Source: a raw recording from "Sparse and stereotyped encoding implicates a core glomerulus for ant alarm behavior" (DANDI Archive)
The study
The authors image odour-evoked calcium signals in the antennal lobe, the first smell centre of the brain, in living clonal raider ants (Ooceraea biroi), and ask how alarm pheromones are represented across its glomeruli and how alike this is between individuals.

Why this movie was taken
It is one of many recordings in which ants received alarm pheromones, general odorants or paraffin oil (negative control); it was not chosen for what it shows. A worker 97-104 days into adulthood received 48% 6-methyl-5-hepten-2-one, an alarm pheromone, from 2.3 to 7.3 s. Olfactory sensory neurons express GCaMP6s, brighter when calcium rises. Right antennal lobe, two-photon; up is lateral, right is anterior, though the picture may be rotated or mirrored. Left: fluorescence, dim planes brightened. Right: rise over the first two volumes, black 0% or less to white +253%; falls are not shown. Each frame projects 8 of 33 planes (15 µm apart, 35-140 µm deep), so depth is lost. 40 volumes, about 1.2 s apart, 0 to 47.18 s; 0.385 µm per pixel. Sideways shifts were cancelled per plane; bleaching and depth drift were not corrected, and movement can cause speckle, patches or bright edges on the right.

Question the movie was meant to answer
Does calcium in the sensory axons change around this odour pulse, and if so where, when and for how long?

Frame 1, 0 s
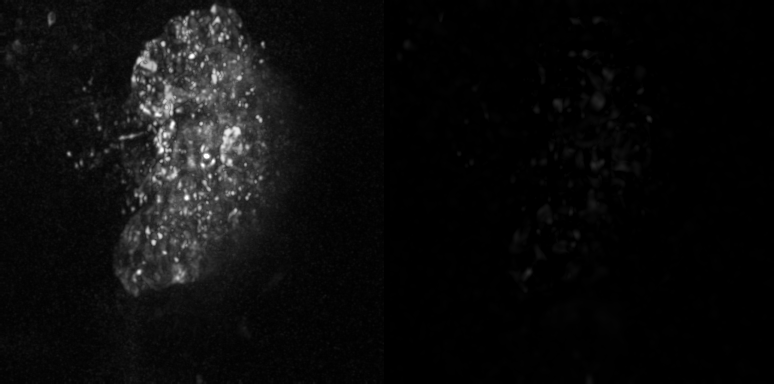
The sensory axons are at rest, about 2 s before the odour arrives. Olfactory sensory neurons in the ant's antenna send these axons into the antennal lobe, where they end in glomeruli, small knots of synapses that are thought, as in other insects, to each gather neurons carrying the same odorant receptor. Clonal raider ants have around 500 of them. When an odorant binds its receptor, the neuron depolarises and spikes, calcium enters the axon terminals through voltage-gated channels and drives transmitter release, and GCaMP6s brightens. Projection neurons and local interneurons, which receive and reshape this input, carry no reporter here, so we see only the lobe's input. The alarm pheromone pulse will test which glomeruli it recruits, and whether their calcium outlasts it.

For now, resting GCaMP6s fluorescence outlines the lobe's lobulated neuropil, dotted with bright puncta. These could be axon varicosities, dense reporter or autofluorescent material, so brightness alone does not mean activity. Some puncta and a thin streak beyond one edge may belong to incoming axons. The rise map holds only faint, scattered patches with no strong glomerulus-sized response; because this volume helps define the baseline, they probably reflect noise, slight movement or small spontaneous fluctuations.

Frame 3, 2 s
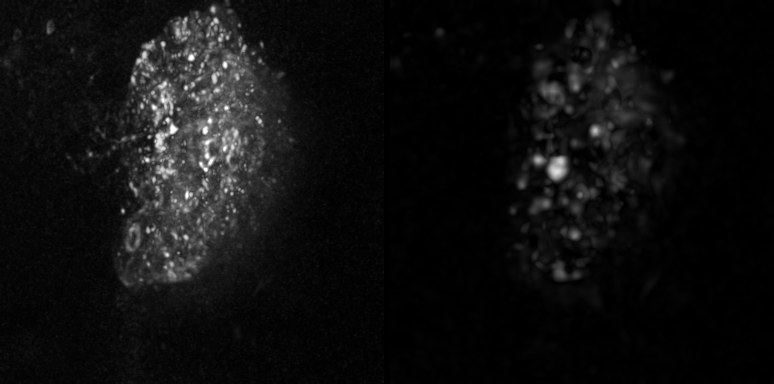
The brain is moving through the imaged planes as the alarm pheromone arrives, so the first strong rise cannot yet be credited to the sensory axons. The movement began before the odour: by 1 s, more than a second ahead of the 2.3 s onset, a ring-like profile had already appeared at one end of the lobe and puncta had rearranged. The next step, to 2 s, is about as large and starts to fade the incoming streak. Those first two volumes set the baseline, so the rise map hides the earlier step and shows mainly what moves in afterwards.

At 2 s one compact, roughly glomerulus-sized spot rises to more than +200%, with smaller spots near it and elsewhere in the lobe. Axons sharing a receptor for this ketone would load with calcium together in just this way. But in this ant's isopropanol trial the same site also rose at about 2.4 s, to roughly +70% and for a single volume. A shift of bright terminals into the planes, perhaps helped by the air pulse or a muscle twitch, is therefore at least as likely. A ketone response could still be added to it.

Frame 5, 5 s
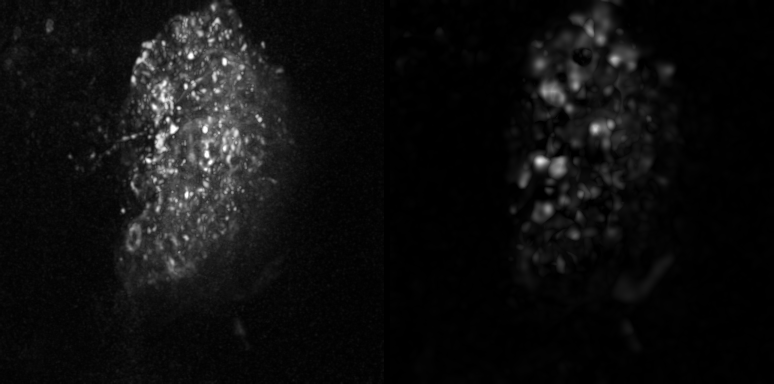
The alarm pheromone is still flowing, but the sensory axons give no secure sign of a response yet, because the brightest sites are also those most sensitive to movement. The strongest glomerulus-sized spot brightens further by 4 s, then clearly weakens by 5 s, though it stays above baseline. Its small neighbour strengthens as it dims, and several other compact spots hold or grow in the same places. Persistence in fixed places would fit receptor-specific axons. It would equally fit a brain that has settled at a new depth: in this ant's isopropanol trial the same pair and a matching compact site became strong long after the pulse, as the brain drifted.

The early drop is harder to read. Receptor adaptation, or GABA from local interneurons acting on the terminals as in other insects, could reduce calcium entry during the pulse. But the tissue is still moving: the incoming streak sharpens again, curved profiles appear along the lobe's edge, and elongated patches rise outside it. Part of that glomerulus has probably shifted in depth, and the neighbour's gain could be the same shift.

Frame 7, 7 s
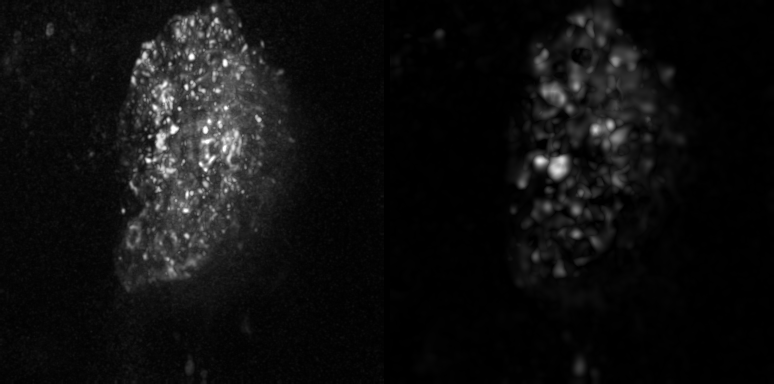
In the alarm pheromone's last moments, sensory axons in one glomerulus may be starting to gain calcium: a patch beside two compact spots strengthens at 7 s. It belongs to a loop-shaped glomerulus near the middle of the lobe. That loop was no brighter than before the odour through 5 s, and only a few percent brighter at 6 s, when it was seen in almost the same section as at 1 s. At 7 s its raw fluorescence is about 10% higher. The gain is small and the section has shifted again, so it is only suggestive.

The paired spots are less informative. The strongest one, which had weakened at 5 s, climbs again through 6 and 7 s, while its small neighbour dips and recovers. Neither adaptation nor GABA feedback easily explains recovery under a constant odour, which weakens those explanations. Changing depth explains it better: the incoming streak fades as the spot regains strength, much as it faded when the spot first appeared. A lower spot's fading and the denser speckle at 7 s are equally uncertain.

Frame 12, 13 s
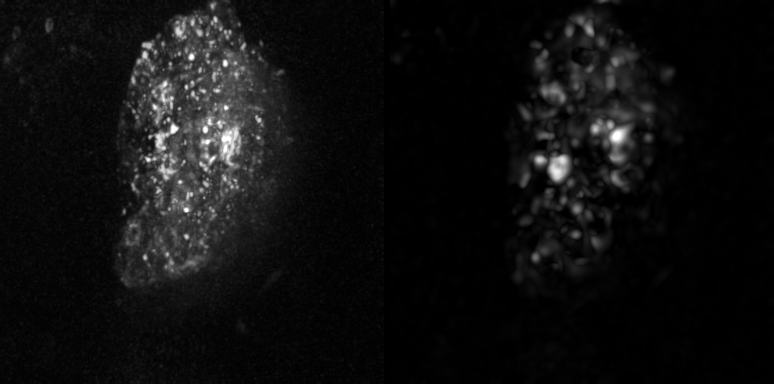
Sensory axons in one glomerulus keep gaining calcium after the alarm pheromone has been switched off. The patch that strengthened at 7 s, beside the paired compact spots, climbs through 13 s, when it reaches the rise map's ceiling. Raw fluorescence of the loop-shaped glomerulus beneath it rises as well, from about 10% above its pre-odour level at 7 s to about 40% at 13 s, while the rest of the lobe dims slightly. The climb continues as the brain shifts back and forth, so jitter alone explains it poorly, although slow depth drift may inflate it. These axons may keep firing because ketone lingers in the air or on the antenna, or because they respond slowly or to odour offset; the movie cannot separate these.

The first strong spot also outlasts the pulse, but swings down at 10 s, up at 11, down at 12 and up at 13. It dips when elongated structures outside the lobe appear, while its small neighbour tends to change the opposite way. That fits depth changes, so its true decay cannot be timed. Other compact sites remain raised, and no general return to baseline is visible.

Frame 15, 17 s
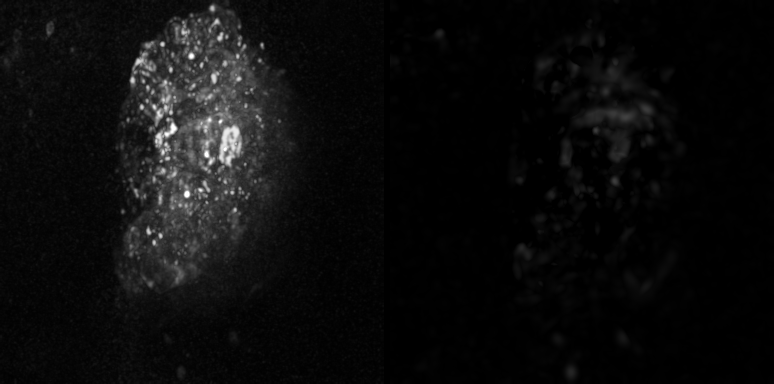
The brain slips back almost to its depth of 1 s, and this exposes one glomerulus whose sensory axons hold more calcium than before the odour. Between 16 and 17 s nearly every apparent rise collapses together. The paired spots vanish, puncta return to their early arrangement, and the ring-like profile is no longer the crisp ring of 1-2 s. Separate receptor groups would hardly stop in unison, and GCaMP6s usually needs longer to dim from such large rises. Most of the strong signal was therefore probably displacement.

The loop-shaped glomerulus, about 15 by 9 µm, behaves differently. It is now seen in nearly the same section as at 1 s, yet its raw fluorescence is about 40% higher, while the tissue around it is slightly dimmer. The rise map shows the same gain as a weak patch, because at this depth the much larger apparent rise is gone. Ten seconds after offset, this is the best evidence so far for calcium evoked by the ketone. In this ant's other ketone trial the matching glomerulus also brightened; in its isopropanol trial it did not at comparable depths. A faint arc also remains and could be residual activity or imperfect realignment.

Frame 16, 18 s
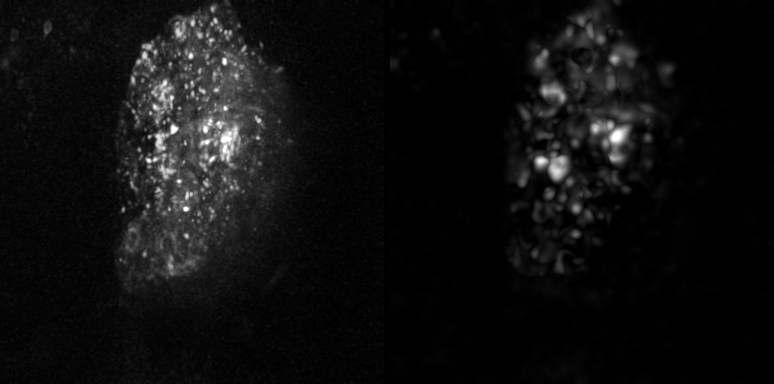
The brain has probably slipped back into its displaced position, because the apparent calcium rises return across the lobe as abruptly as they vanished. No ketone has been delivered for about 11 s, and axons with different receptors would hardly restart together. The raw view changes with them: the glomerulus-sized loop seen at 17 s breaks into puncta and thicker strands, and puncta near the lobe's end rearrange. A muscle contraction or gut movement could shift the brain this fast.

The strongest rise lies within that same loop-shaped glomerulus, now cut at another level. Its raw fluorescence stays within about 6% of the 17 s value, so its axons probably still hold raised calcium, while the jump in the rise map mainly reflects the change of section. The return of the other spots cannot be counted as renewed firing. The faint arc stays in place through both volumes, so it is less tied to this jump, though slow drift or residual calcium could explain it.

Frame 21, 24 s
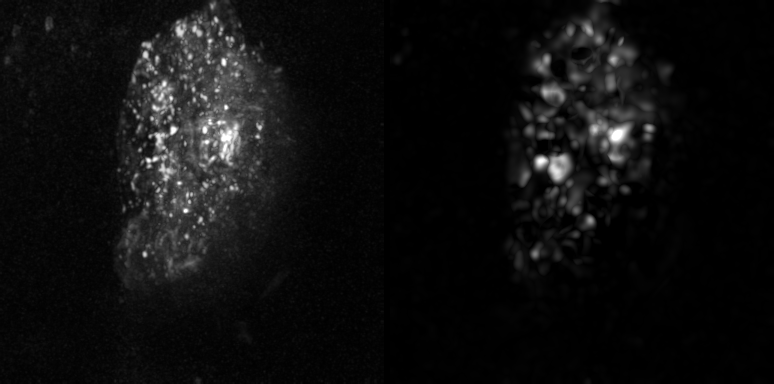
The loop-shaped glomerulus still shows raised fluorescence 17 s after the alarm pheromone stopped, so its sensory axons probably still hold calcium. Its raw signal at 24 s is close to that at 17 s and nearly 40% above the level before the odour. The late-climbing patch in the rise map lies on it but is clipped at the top of the scale, so its steadiness there hides any modest change. Firing sustained by lingering ketone is possible. For the paired spots and the upper compact site, whose rises also hold, a lasting depth displacement is the better explanation, since axons that had stopped firing should clear calcium and let GCaMP6s dim within several seconds.

The brain meanwhile seems to rock between repeatable positions. Two small spots near the lobe's edge and a rounded one lower down are present at 19 and 21 s, vanish or fade together at 22 s, as at 18 s, and are back by 23 s. Axons of different receptor types would hardly switch in such unison. The pair again trades brightness, and elongated structures outside the lobe come and go. Muscle, gut or haemolymph pumping may cause this, but the movie does not show which.

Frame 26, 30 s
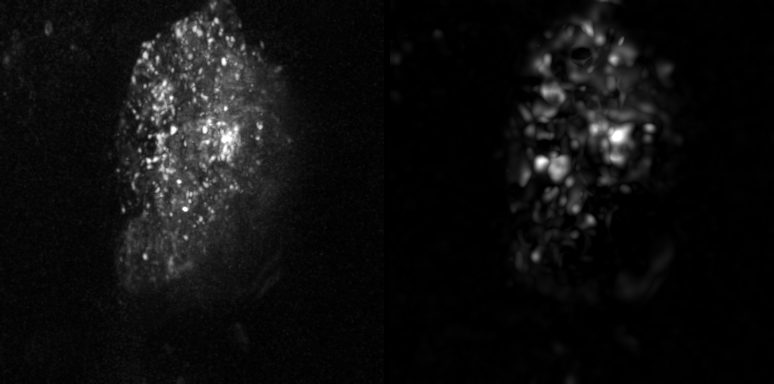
The sensory axons of the loop-shaped glomerulus have lost little of their raised signal 23 s after the alarm pheromone stopped. Its raw fluorescence is about 5% lower at 30 s than at 24 s and still roughly 30% above the pre-odour level. The rise map cannot show this small decline, because the patch over that glomerulus remains clipped at its ceiling. Ketone lingering on the antenna could keep these axons firing, although the changed depth still contributes to the amount. The other main sites also keep their places, which fits a lasting displacement, so the length of any response there remains hidden.

The brain also keeps rocking around that displaced position. The two small edge spots disappear at 25 s, stay faint through 28 s and are strong again at 29 and 30 s, while the rounded lower spot weakens and then returns. Elongated structures beyond the lobe come and go as well: they are weak at 29 s but prominent at 30 s, now together with the edge spots. That breaks a simple two-position picture; planes are probably caught at different moments of the movement, which may be faster than the 1.2 s sampling.

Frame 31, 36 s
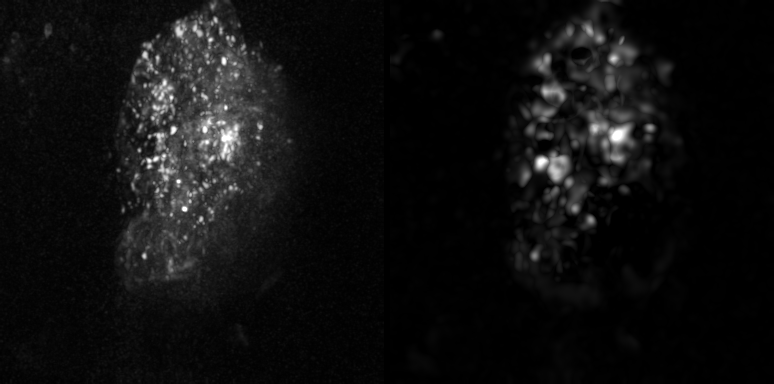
The loop-shaped glomerulus keeps its raised signal 29 s after the alarm pheromone stopped, while most other changes between 30 and 36 s come from the brain's position. At 33 s the larger of the paired spots dims sharply while its compact neighbour holds better, and the edge spots and rounded lower spot fade. By 34 s the pair and lower spot have largely recovered; the edge spots follow by 35 s. Elongated structures beyond the lobe are prominent at 33 s and weak by 35 s. Axons with different receptors are unlikely to pause and resume so closely together, so another brief depth excursion explains this best.

The late-climbing patch barely changes through that excursion, partly because the rise map is clipped there. The raw fluorescence of its glomerulus agrees, though: it stays within a few percent from 30 to 36 s, including 33 s. Its axons may span more depth than the smaller sites. Together with the bright loop at 17 s, this steadiness favours calcium that really remains raised, although the displaced section prevents an exact measure of how much.

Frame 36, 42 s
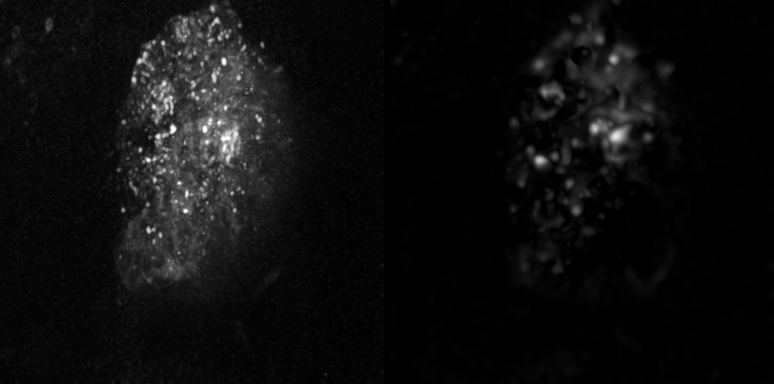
The brain makes another partial return toward its early depth at 42 s, and the loop-shaped glomerulus again stays bright while other apparent rises drop. From 36 to 41 s the paired spots, the late-climbing patch and the upper compact site change little. One volume later the larger of the pair nearly vanishes, its compact neighbour dims but survives, and the edge spots and lower speckle fade. After so long a plateau, axons with different receptors would hardly fall silent together. The raw view rearranges too, with new puncta and a blurred ring-like profile at the lobe's end. This looks like a milder version of the 17 s collapse.

The late-climbing patch shrinks and dims in the rise map, but the raw glomerulus regains an open, strand-like outline partly resembling its early section. It is still about 20% brighter than before the odour, against about 40% at 17 s, while the lobe as a whole has dimmed by some 15%. Nearly 35 s after offset its axons therefore probably keep part of their calcium, although bleaching and the imperfect depth match leave the size of the decline uncertain.

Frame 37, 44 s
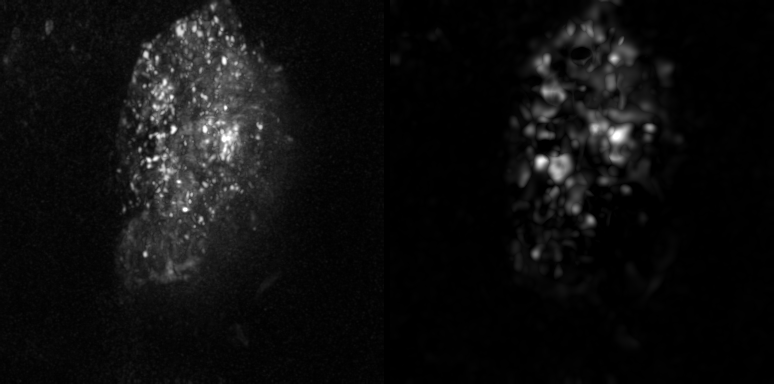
The brain swings back to its displaced depth, and the sensory axons regain most of their apparent rises by 44 s, more than 36 s after the alarm pheromone stopped. The larger of the paired spots reappears at nearly full size, its compact neighbour and the late-climbing patch brighten, and the edge spots and lower spots return. No new odour pulse could restart axons with different receptors together, so the drop at 42 s was not general calcium clearance. This repeats the 17-18 s reversal in milder form. The loop-shaped glomerulus under the patch hardly changes in raw fluorescence across the swing, as expected if its signal depends less on depth.

The larger paired spot keeps a dimmer centre within a brighter rim, as it has at displaced depth since about 30 s. In honeybees, branches of at least some sensory axons lie mainly in the outer regions of a glomerulus [PMC4148592], so this could be a single glomerulus in cross-section. A similar rimmed profile appeared near this site in the ant's isopropanol trial. It therefore identifies a structure and does not show that its axons are active.

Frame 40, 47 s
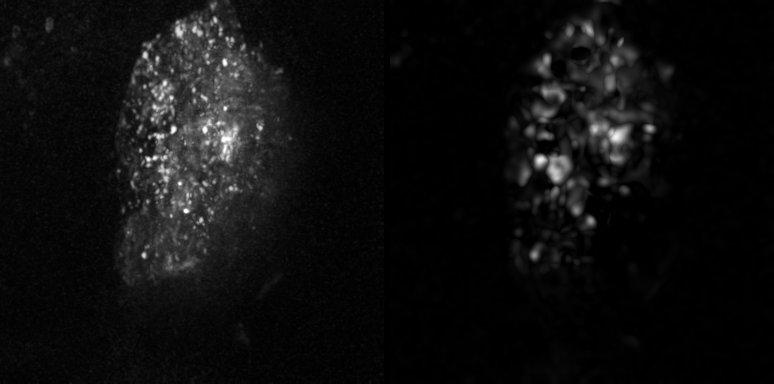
The sensory axons of the loop-shaped glomerulus end the recording above their pre-odour signal but in slow decline, almost 40 s after the alarm pheromone stopped. Its raw fluorescence is about 15% above the level at 1 s, down from about 40% at 13-24 s, although section and bleaching affect both figures. The late-climbing patch dims slightly too. The paired and lower spots keep their places from 44 to 47 s. A small spot near the lobe's upper end weakens between 45 and 46 s and then holds, a step that suggests a small local shift better than calcium clearance.

So the ketone most likely raised calcium in at least this one glomerulus, with a gain first visible at about 7 s and lasting tens of seconds. In this ant's other ketone trial the matching glomerulus brightened and returned to its starting level about a minute into the recording, and a similarly placed one brightened late in two other ants. The first strong spot is a weaker candidate, because isopropanol gave a smaller rise there at the same moment. Depth-corrected data and repeated trials, compared with paraffin oil, could settle the size and end of both.

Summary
Olfactory sensory neurons carry odour information from the antenna to antennal-lobe glomeruli. When their receptors bind an odorant, the axons fire, calcium enters the terminals and GCaMP6s brightens. At 0-1 s the rise map held only faint patches, but the brain was already shifting in depth before the odour. At about 2 s, as the alarm pheromone arrived, one compact glomerulus-sized spot and several others rose strongly. From about 7 s, near the end of the pulse, a loop-shaped glomerulus near the middle of the lobe began to brighten, and by 13 s its raw fluorescence was about 40% higher. At 17 s the brain slipped back almost to its depth of 1 s: nearly every mapped rise vanished, yet this glomerulus stayed about 40% brighter than before the odour in nearly the same section. The rises returned at 18 s and largely held to 47 s, with partial joint drops at 33 and 42 s that reversed within a few seconds. Axons with different receptors would hardly switch in such unison, so displacement probably accounts for most of the plateau, but not for this glomerulus.

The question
Calcium probably rises in at least one glomerulus. Its fluorescence was near its pre-odour level through 6 s, rose from about 7 s, was highest at 13-24 s and slowly declined, to about 15% above its early level at 47 s. The 17 s volume is the strongest evidence, because depth then nearly matched 1 s. The matching glomerulus brightened in this ant's second ketone trial, returning to its starting level about a minute into the recording, and did not brighten at comparable depths with isopropanol. The earlier paired spots are doubtful. Isopropanol gave a smaller, one-volume rise at the larger one at the same moment, and both became strong in that trial when the brain drifted. A brief ketone response there could still be hidden. Exact size, onset and end need depth correction.

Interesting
1. The brain began shifting before the odour, between 0 and 1 s, and the displacement largely persisted. It also drifted in this ant's isopropanol trial, so it was probably not a specific alarm response. Muscle, gut or haemolymph movement may drive it. Confidence is high for the timing and low for the cause. Filming the body while imaging depth faster, with paraffin oil as control, would test it.

2. One glomerulus responded slowly and for tens of seconds to a 5 s pulse. A similarly placed glomerulus brightened from about 8-10 s in two other ants given this ketone, although identity was not established. Ketone lingering on the antenna or slow receptor activation could explain it. In Drosophila, sensory axons also carry odour-specific calcium signals after a stimulus ends [PMC5960692]. Confidence is moderate that calcium rose and low for the mechanism. Varied pulse lengths and doses, with odour measured at the antenna, would separate these.

3. The larger of the paired spots had a dimmer centre and brighter rim from about 30 s. Sensory axons may fill mainly the glomerulus's outer layer, as reported in honeybees [PMC4148592]. A similar profile appeared near this site with isopropanol, so it marks structure, not a ketone response. Confidence is moderate that it is one glomerulus and low for layering, since displacement can also brighten edges. Fixed-tissue imaging of sensory axons with a synaptic counterstain would test it.

